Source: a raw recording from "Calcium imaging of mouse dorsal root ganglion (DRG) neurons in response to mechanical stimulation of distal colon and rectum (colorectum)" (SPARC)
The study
The authors image dorsal root ganglia (DRG, T12 to S1) kept alive ex vivo and still connected to the mouse colorectum, to characterise and locate sensory neurons responding to mechanical and chemical stimuli there.

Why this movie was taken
It is one of many routine recordings, not chosen for what it shows. It films the S1 DRG of a female mouse, 18.5 weeks, zymosan group (treatment details not given). VGLUT2 sensory neurons express GCaMP6f (brighter when calcium rises); widefield. The stimulus, read from the file name, is probably graded colorectal distension (15 to 60 mmHg); onset times are not recorded. Top: fluorescence, reduced in size. Bottom: the same field aligned, each spot's rise over baseline relative to its surroundings (black none, white 4%), lightly smoothed; it hides field-wide changes, and movement, focus shifts or debris can light it up. Rings or crescents there when tissue shifts are probably dust on the optics. 175 frames over about 35 s (estimated), one in 12 kept, so brief events can be missed. Scale unknown. Only a small share of a ganglion's neurons serve the colon.

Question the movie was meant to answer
Do any neurons in this ganglion change their calcium signal during the recording, and if so, which and when?

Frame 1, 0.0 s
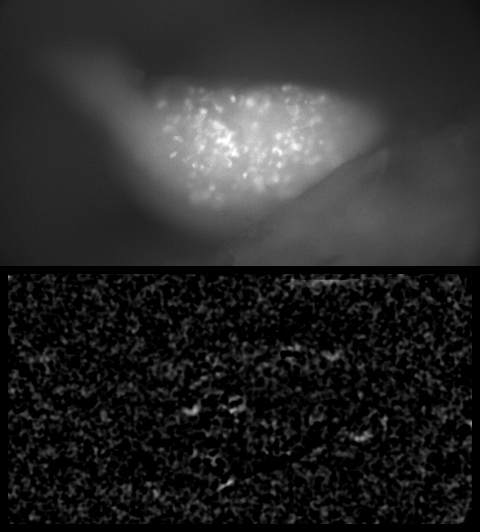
This sacral dorsal root ganglion houses the cell bodies of sensory neurons, each normally with one axon that splits toward the periphery and the spinal cord. From S1, a minority reach the distal colon and rectum, mainly through the pelvic nerve. In colonic afferents generally, stretch opens mechanosensitive channels in the endings. Spikes run toward the cord and can invade the soma, where voltage-gated calcium channels open and GCaMP6f brightens. The soma thus reports firing that began in the gut. Graded distension, if that is the stimulus, would probe which neurons respond and at what pressure. Zymosan, used elsewhere to sensitise colonic afferents, might lower those thresholds, but one recording cannot test that.

The ganglion appears to be near rest. Many VGLUT2 somata stand out in clusters, with a paler zone between them that is probably axon bundles or deeper cells, and the tissue tapers into a nerve or root at one end. Bright somata need not be active: indicator level, resting calcium and depth also set brightness. The rise map shows no convincing round, soma-sized increase. Its few faint crescents, some at the ganglion's edge or beyond the clusters, fit dust or slight movement better than firing.

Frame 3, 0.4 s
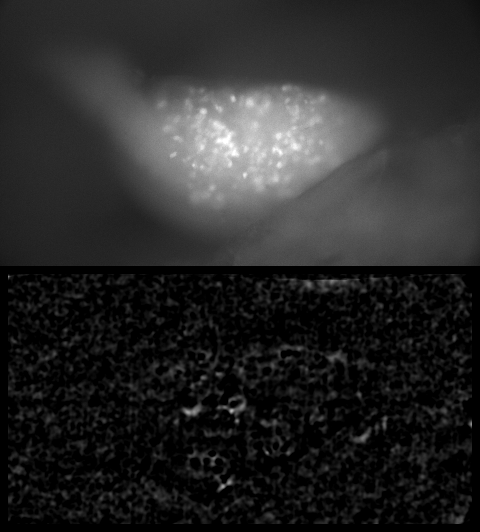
The ganglion stays quiet: no VGLUT2 soma shows a convincing calcium rise over this 0.4 s. GCaMP6f usually brightens within a few hundred milliseconds or less of a burst of spikes, so a strong volley from the gut starting early in this interval should have begun to light up a whole cell body. Instead, the somata keep their brightness pattern, and the same crescents persist in the rise map from the start with almost no growth.

Thin rims now stand out a little more around dark, soma-sized centres in the clusters and along the ganglion's edge. Calcium entering a firing neuron would be expected to fill the soma image, so edges without centres point to the tissue sitting slightly off its baseline position or focus. Colonic afferents here may be silent because distension has not begun or is below their threshold; sparse single spikes could also go undetected.

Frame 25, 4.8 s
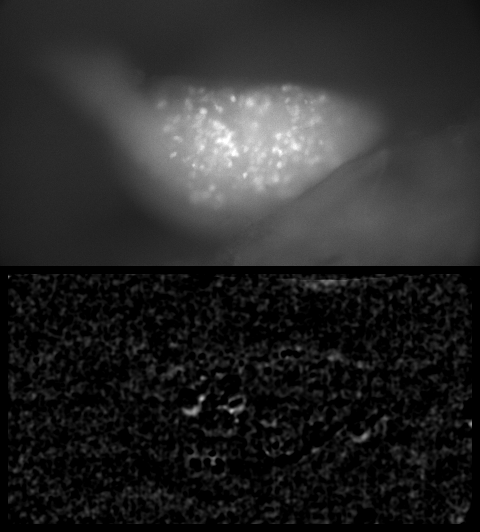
One neuron in the denser cluster becomes active, the first calcium response of the recording. Beside the long-standing crescent, a compact spot starts to brighten at about 4.2 s and stands roughly 3% above its earlier level by 4.6 to 4.8 s. It fills a round, soma-sized area, and the ganglion keeps its position throughout, so movement is a poor explanation. A rise spread over about half a second probably reports a short burst: spikes invade the soma, open voltage-gated calcium channels, and calcium accumulates with each one.

No other VGLUT2 soma brightens with it, so ongoing discharge in one cell is likelier than a response to a stimulus shared by many afferents. Spontaneous calcium transients occur in inflamed mice in vivo (PMC11017743), but whether this neuron serves the colon, or is sensitised, is unknown. Weak or sparse firing elsewhere, and neurons outside the focal plane, could still be missed.

The streak at the ganglion's lower margin fades by about 2.6 s, while the other rims and crescents hold their places. Signal lost there, away from the soma clusters, fits a slight local tissue shift better than a neuron's calcium recovery.

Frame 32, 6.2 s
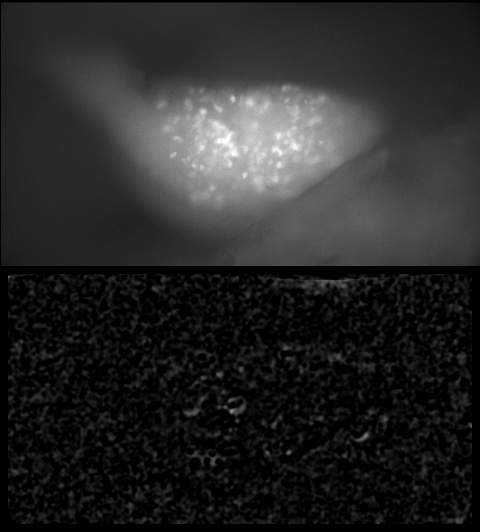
The active neuron clears its calcium, and then the ganglion is pulled away from its resting position. The spot beside the crescent halves between 4.8 and about 5.1 s and is close to its starting level by 5.4 s, while the tissue stays still and the crescent keeps its brightness. A single soma dimming alone over about 0.6 s is what pumps, mitochondria and GCaMP6f unbinding should produce after a short burst, so this supports firing rather than an edge effect.

Between 6.0 and 6.2 s the whole ganglion shifts by roughly a third of a soma width, and the crescent in the denser cluster dims together with the one near the lower edge. That common step is mechanical. The crescents fade because the tissue now lies nearer the rise map's reference position, which is evidently not its resting position.

If the stimulus is graded distension, this could be the first inflation tugging the ganglion through its attached nerve, but pressure is not recorded. No soma has yet brightened with the movement in a way that separates from it.

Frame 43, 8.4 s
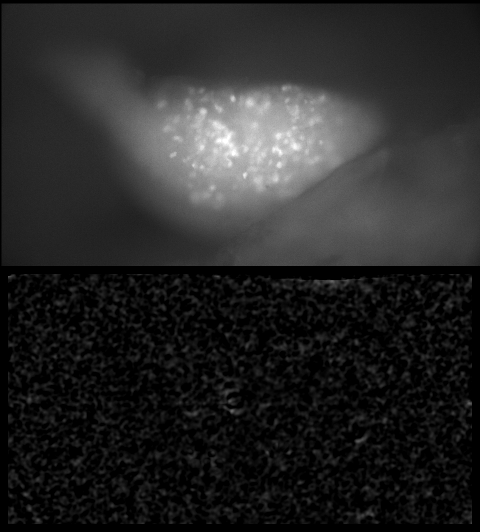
The ganglion settles into a pulled position, and no VGLUT2 soma gives a response that can be separated from the movement. It comes to rest roughly half a soma width from where it began by about 6.4 s and holds there to 8.4 s. The rims around dark, soma-sized centres at the lower edge of the denser cluster mostly fade by 6.6 to 7.0 s, and the crescents weaken, because this position lies close to the rise map's reference.

A quick shift that then holds fits a maintained pull, such as a distension step, better than a single gut twitch, though this is still an inference. Many somata change by 1 to 2% with it, most brightening but some dimming. Stretch-driven firing should not dim cells, so tilt or refocusing probably explains most of these changes.

The neuron that fired near 4.7 s brightens faintly at 6.2 to 6.6 s, by about 1%. This could be a brief discharge at the onset of the pull, but it coincides with the lurch and cannot be told from it. No sustained discharge is evident; steady firing already present in the baseline would be hidden.

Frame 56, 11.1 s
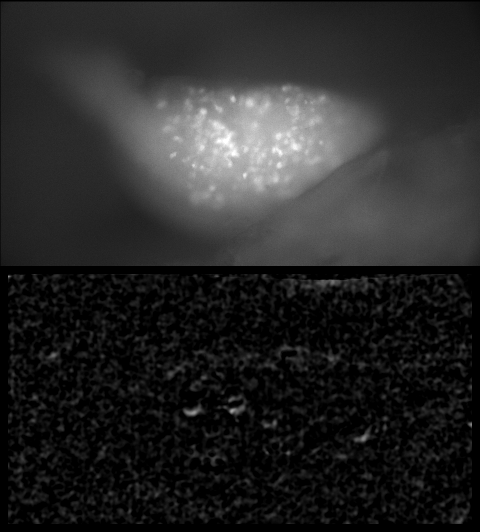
The ganglion is released from its pull and swings most of the way back to where it began, with no convincing calcium response in any VGLUT2 soma. It creeps a little further from rest until 10.7 s, as loaded soft tissue does, then returns between 10.7 and 11.1 s, stopping short of its starting position. The arcs brighten together as it returns: two in the denser cluster, a smaller one between the clusters, the familiar one near the lower margin, and faint ones along the upper border and out beside the nerve or root, where no somata are evident. They are mostly curved edges and largely recreate the opening pattern, so they mark position rather than firing.

The pull lasted about 4.7 s. In a published version of this preparation each distension step lasts 5 s (PMC6513768), so the first inflation of a graded series is a good candidate for its cause. If so, the weakest step has passed without a sustained response in focus. Low-threshold afferents would be expected to answer it, but none need lie in this plane, and a weak response could hide beneath the motion.

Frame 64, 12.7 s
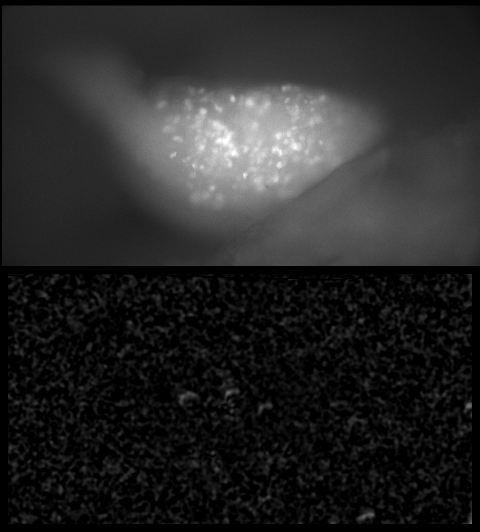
The ganglion is pulled again, and still no VGLUT2 soma reports firing. It stays near its resting position from 11.1 to about 12.3 s, with the arcs steady, then moves away quickly between 12.3 and 12.7 s, already further than during the first pull. The two arcs in the denser cluster weaken by 12.5 s and reappear faintly on the opposite side of their dark centres at 12.7 s, while the arc near the lower margin vanishes and another appears well outside the ganglion. Calcium in a firing neuron would not switch sides like this. These arcs are best read as dust fixed on the optics, with the tissue sliding past it.

The pause between pulls was about 1.7 s. A hold, a short release and a larger pull are what successive pressure steps would produce if the colorectum tugs on the nerve, so this is probably the start of the second distension step. The somata in focus showed no afterdischarge in the pause, and no cell body yet fills at the new onset.

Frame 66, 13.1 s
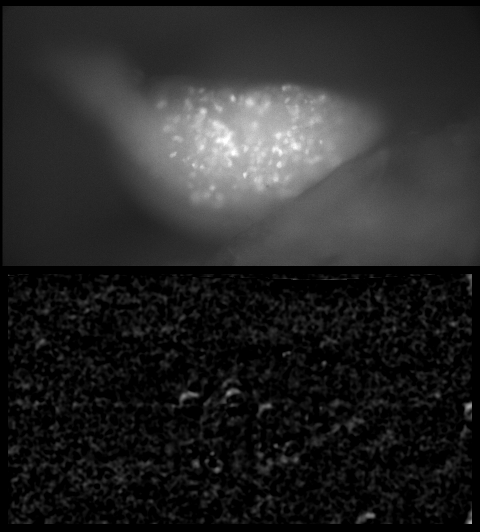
The ganglion reaches its second pulled position, and no VGLUT2 soma gives a clear calcium response. It arrives by 12.9 s, roughly three-quarters of a soma width from rest, and holds at 13.1 s. The arcs that switched sides at 12.7 s strengthen with it.

New small signals appear by 12.9 s: a broken ring and patches near somata along the lower part of the ganglion, and two compact spots near bright somata at its upper border. Distension is meant to recruit afferents at just such an onset, and several sharing one stretch could start together. But these signals rise in step with the arcs, and while many somata brighten by 1 to 2%, a few dim by a similar amount. A slight tilt or focus change produces both signs; added firing should produce only one.

The two upper spots are the better candidates for neurons, though still weak. Calcium in an active soma should brighten the whole cell and then follow its own course, whereas a motion signal should vanish when the tissue returns.

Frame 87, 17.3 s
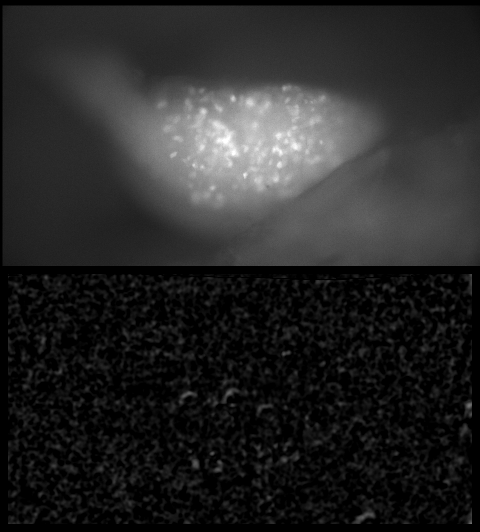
The ganglion holds its second pulled position to 17.3 s, and no VGLUT2 soma gives a convincing response. It eases back only slightly over the hold, as soft tissue relaxes under a steady load, and the arcs keep the same side throughout.

The small signals at the lower tip become clearer from about 14.5 to 16.5 s. What I called a broken ring now looks more like separate spots among neighbouring somata. Slowly adapting afferents answering a sustained stretch could do this. However, a line along the ganglion's lower margin, where no somata stand out, strengthens over much the same period, and the spots show no burst or adaptation of their own. Slow tilt or focus drift is more likely. Line, spots and arcs look weaker together at 17.3 s although the tissue has not yet moved, so that dimming belongs to the time-smoothed map rather than to calcium clearance.

Of the two upper-border candidates, one is lost and the other persists faintly beside a bright soma. While the tissue remains displaced, that is not yet evidence of firing.

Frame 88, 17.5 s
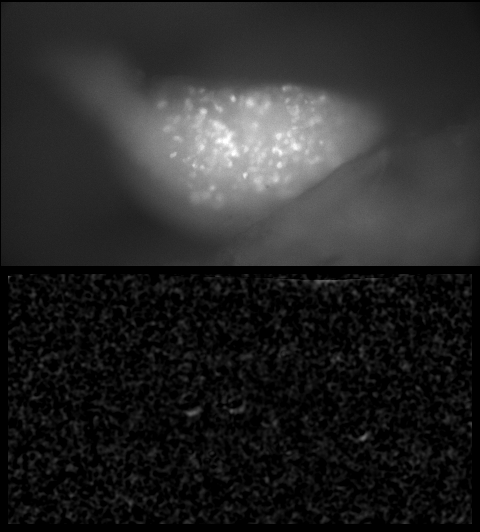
The ganglion is released for the second time, and the last candidate responses disappear with its pulled position. Within 0.2 s the two arcs in the denser cluster switch to the opposite side of their dark centres, the arc well outside the ganglion vanishes, and the familiar one near the lower margin returns, reversing the change at 12.7 s.

This is the test set at 13.1 s, and the candidates fail it. The spots among somata at the lower tip and the one beside a bright soma at the upper border fade into the background together, nearly all of it within one sampled interval. The neuron that fired near 4.7 s needed about 0.6 s to clear its calcium, so these signals are better read as somata shifted or refocused by the pull.

The second pull lasted about 4.8 s, close to the first and to the 5-s distension steps used in this preparation (PMC6513768). No VGLUT2 soma in focus has shown a sustained response to either probable step.

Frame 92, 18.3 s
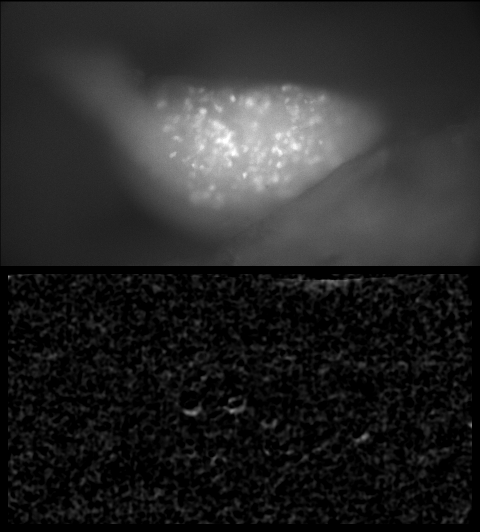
The ganglion completes its return to near its resting position and stays there, with no VGLUT2 soma in focus reporting firing. The arcs in the denser cluster strengthen by 17.7 s and then hold, and the small arc between the clusters returns. Together with the one near the lower margin, they largely recreate the pattern of 11.1 s, so the tissue has come back to the same relaxed place, still slightly short of where it began.

That small, lasting offset is what creep in a loaded nerve and its connective tissue would leave. A faint line along the lower margin also emerges by 18.1 s. It appeared earlier under the opposite displacement, so it fits the border with neighbouring tissue better than neurons. The tiny spots at the edge of the sparser cluster never fill a cell body.

An afferent strongly driven by the second pull might keep firing briefly or clear calcium slowly here. None does visibly, though weak firing could still hide beneath the small residual motion.

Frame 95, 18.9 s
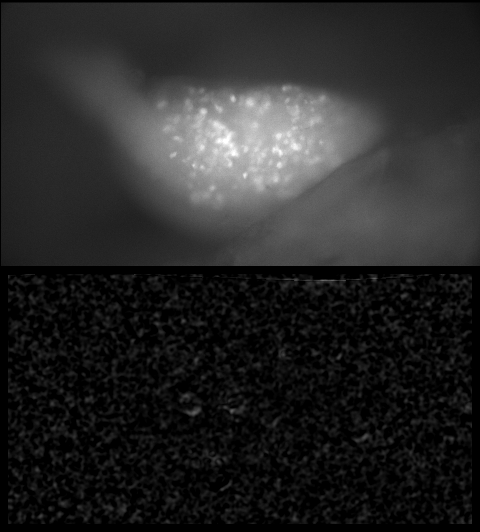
The ganglion ends its second rest and begins to be pulled again, and no VGLUT2 soma in focus reports firing. It stays near rest until 18.7 s, when only the faint line along the lower margin has faded. By 18.9 s the arcs in the denser cluster, between the clusters and near the lower margin all dim together, and one in the denser cluster gains a faint rim on the opposite side, as the tissue starts to slide past the dust.

No soma brightens alone during the pause. The rest lasted about 1.5 s, much like the one from 11.1 to 12.3 s, so the system seems to alternate holds of almost 5 s with short releases. That fits a timed series of pressure steps with deflation between them better than spontaneous gut contractions, which tend to vary more. In a published version of the preparation the bath also contains nifedipine (PMC6513768), which suppresses smooth-muscle contraction. Sparse spikes in colonic afferents could still go undetected.

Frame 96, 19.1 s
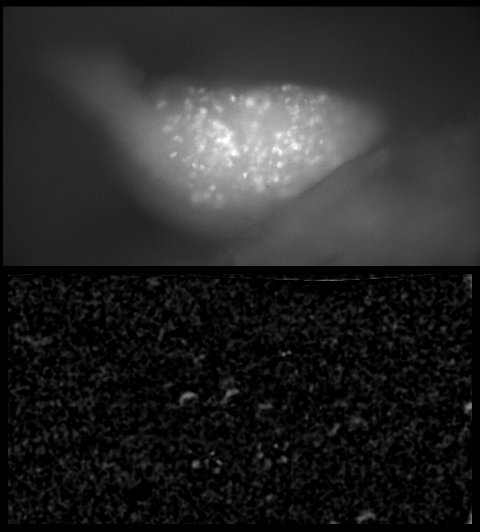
The ganglion is pulled to its outer position within 0.2 s, probably by the third distension step, and its somata again show signals that depend on position more than on firing. The two arcs in the denser cluster switch sides, the arc near the lower margin disappears, and the one well outside the ganglion returns, as at 12.7 to 12.9 s.

Several compact spots appear with this movement, among somata at the lower tip, along the lower edge of the sparser cluster and as a pair at the upper border. They are about soma-sized or smaller, and much the same places lit up during the previous pull and faded on release. Colonic afferents recruited by a repeated stretch could also reappear together, and GCaMP6f can rise this fast. But the spots rise in step with arcs that lie away from any neuron, and a few somata dim as these brighten, so tilt or refocusing is more likely. A spot that outlasts the next return would argue for calcium.

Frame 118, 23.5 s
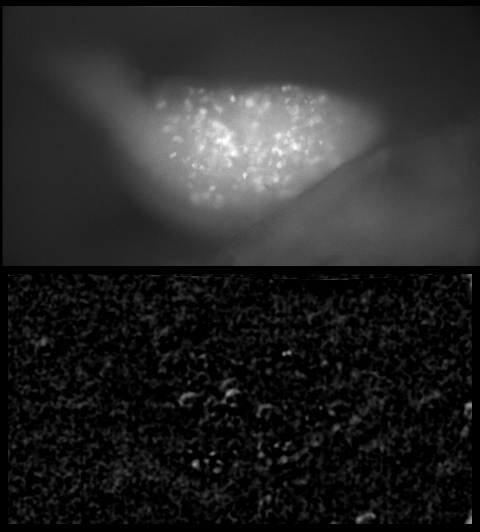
The ganglion stays in its pulled position for the full 4.4 s, and no VGLUT2 soma gives a convincing calcium response. The arcs in the denser cluster keep the same side, and the spots at the lower tip and the pair at the upper border persist without clear growth or decay. A phasic burst should peak and fade over this time, but slowly adapting afferents can fire throughout a held stretch in other preparations, so a plateau alone cannot exclude firing. The match to the previous pull still favours shifted or refocused somata. The line along the lower margin waxes and wanes while the spots hold, so they are less tightly coupled than I suggested at 17.3 s.

The timing is informative: the pulls that began near 6.1, 12.6 and 19.0 s are about 6.4 s apart. A timed series of distension steps, each held almost 5 s and followed by a short release, would set that pace. The third pull is little larger than the second, so if pressure rises with each step, the movement has nearly reached a limit. Release should come near 24 s and test the spots again.

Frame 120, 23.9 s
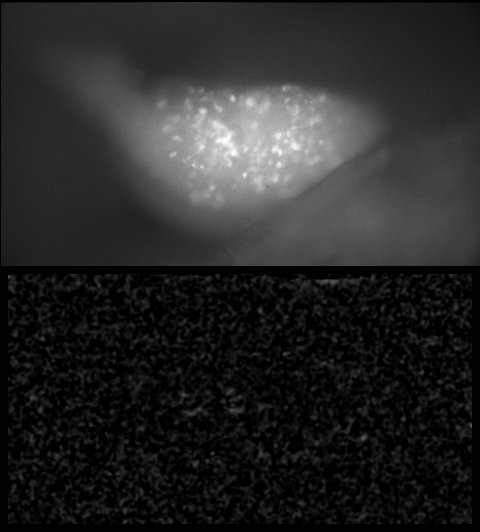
The ganglion is released on schedule, and the candidate neurons again fail the test. It stays pulled until 23.7 s. By 23.9 s it is most of the way back: the arcs in the denser cluster have mostly faded, with faint edges now on the opposite side of their dark centres. The spots at the lower tip and the pair at the upper border drop in the same 0.2 s, leaving only traces barely above background. After more than 4 s of plateau, firing neurons would probably clear calcium more slowly and at differing rates; the single burst near 4.7 s took about 0.6 s to decay. Shifted or refocused somata explain these signals better.

The third pull lasted about 4.8 s, and its release came 6.4 s after the second, as predicted. Such regularity strengthens the case for timed pressure steps, and these would by now include noxious levels if the series is the usual one of 15 to 60 mmHg. If so, no VGLUT2 soma in focus visibly responds in a way that separates from the movement.

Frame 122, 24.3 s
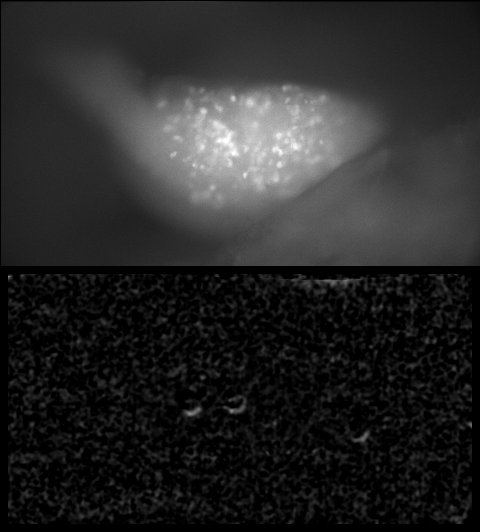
The ganglion completes its return to the resting place it occupied around 11.1 and 17.7 s, and no VGLUT2 soma in focus reports firing. The arcs in the denser cluster and near the lower margin strengthen together by 24.1 s and change little by 24.3 s, so the tissue recoils quickly and then nearly stops.

The last traces among somata at the lower tip are lost in the background by 24.1 s, leaving only faint outlines no stronger than the noise. Their plateau of more than 4 s has thus gone within about 0.4 s of the release, which again fits shifted or refocused somata better than neurons clearing calcium. A tiny spot above one arc in the denser cluster appears at 24.1 s and persists, but it is weak, arrived with the movement and was also present in earlier rests.

This third release supports a repeating mechanical cycle, probably the stepped inflation and deflation of the colorectum. If it holds, the next pull should come near 25.5 s; a spot surviving it would be better evidence of an active afferent.

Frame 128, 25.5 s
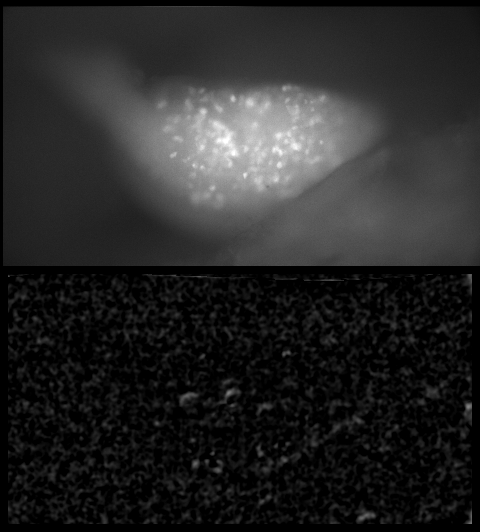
The ganglion is pulled to its outer position on time, probably by a fourth distension step, and no VGLUT2 soma in focus gives convincing evidence of firing. It stays near rest through 25.3 s, and by 25.5 s it has moved the full distance, with the denser cluster's arcs on the opposite side and the arc outside the ganglion back. The tiny spot above one arc is gone from the map by 25.3 s, so it fails the survival test.

Spots return among somata at the lower tip, along the sparser cluster's lower edge and at the upper border, together with the lower margin line. This third visible appearance with the same displacement again favours shifted or refocused somata, although stretch-locked afferents could also repeat.

This is the fourth pull, counting the smaller one from about 6.1 to 10.8 s. Four holds of nearly equal length with short releases between them match a published series of 15, 30, 45 and 60 mmHg, 5 s each (PMC6513768), better than a pump or gut contractions. The movement has not grown in proportion, so it probably reports that inflation occurred more than how strong it was.

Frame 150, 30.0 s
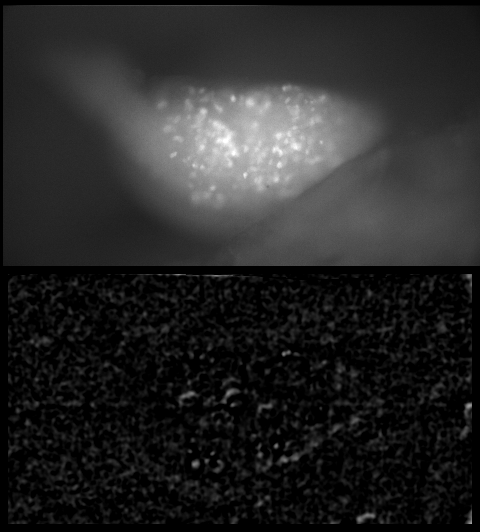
The neuron that was active near 4.7 s probably fires again, more weakly, while the ganglion stays pulled for the fourth time. Its soma in the denser cluster, just beside one of the arcs, brightens by 1 to 1.5% between 27.4 and 28.0 s, peaks near 27.6 s and fades, while the tissue is nearly still. The same spot within the tissue lights up on both occasions although the ganglion has been shifted by much of a soma width against the optics, so this is a cell and not dust. The event comes about 2 s into the hold, and nothing similar occurred in the two previous pulls, so intermittent ongoing discharge is likelier than a response to stretch. It is close to the detection limit.

The remaining signals keep to the movement. The arcs in the denser cluster sharpen by 26.4 s and keep the same side to 30.0 s. The spots among somata at the lower tip and the upper-border pair rise with them and hold nearly steady. Colonic afferents differ in threshold and adaptation, so several stretched together should usually diverge over 4 s. A shared plateau fits shifted or refocused somata better, though slowly adapting firing locked to the position remains possible.

If the roughly 6.4 s cycle holds, release is due near 30.3 s, and the spots should vanish with it.

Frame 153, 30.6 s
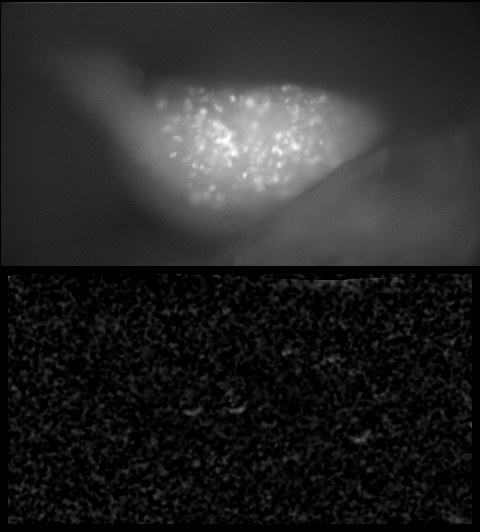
The ganglion is released on cue, and the spots that came with the pull go dim with it, so none gives convincing evidence of firing. It still holds its pulled position at 30.4 s, although the time-smoothed rise map already dims, and by 30.6 s it is most of the way back to rest: the denser cluster's arcs lie on the opposite side of their dark centres, the arc near the lower margin is back, and the lower margin line is gone.

Most spots among somata at the lower tip and along the sparser cluster fall close to background within about 0.4 s. After a plateau of over 4 s, active somata would probably clear calcium more slowly and unevenly. The upper-border pair is the partial exception, still fairly bright at 30.4 s and faintly visible at 30.6 s. Slower calcium clearance could do this, but so could residual misalignment of two bright somata; similar traces lingered at 23.9 s.

The fourth pull lasted about 5 s, like the others, which supports four timed distension steps as the source of the movement.

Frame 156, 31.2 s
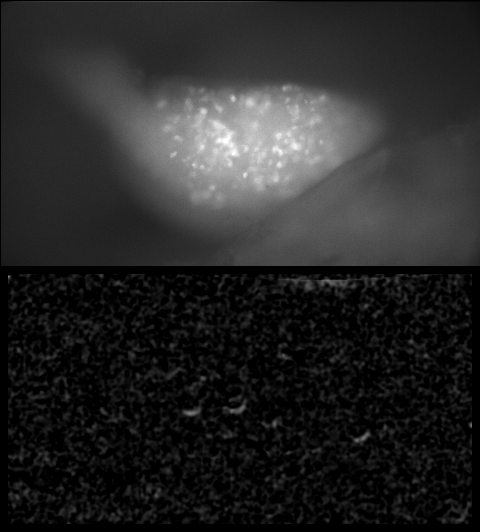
The ganglion settles back near its resting position for the fourth time, and no VGLUT2 soma in focus gives convincing evidence of firing. The arcs in the denser cluster strengthen by 30.8 s and then hold, and the small arc between the clusters emerges over 30.8 to 31.0 s, as after the earlier releases. The tissue again recoils quickly and then nearly stops.

The upper-border pair, the exception in the last note, now separates. One spot is almost lost by 30.8 s, then a faint, slightly shifted streak lies near it at 31.0 to 31.2 s, which fits the edge of a displaced bright soma. Its partner lingers to 30.8 s and sinks to near background by 31.0 s. That slower fade could be calcium clearance, but it is weak, close to noise and follows the movement, so residual misalignment remains likelier.

Four pulls would complete the usual series of four pressures, so the ganglion may now stay at rest; another pull near 31.9 s would argue against that reading.

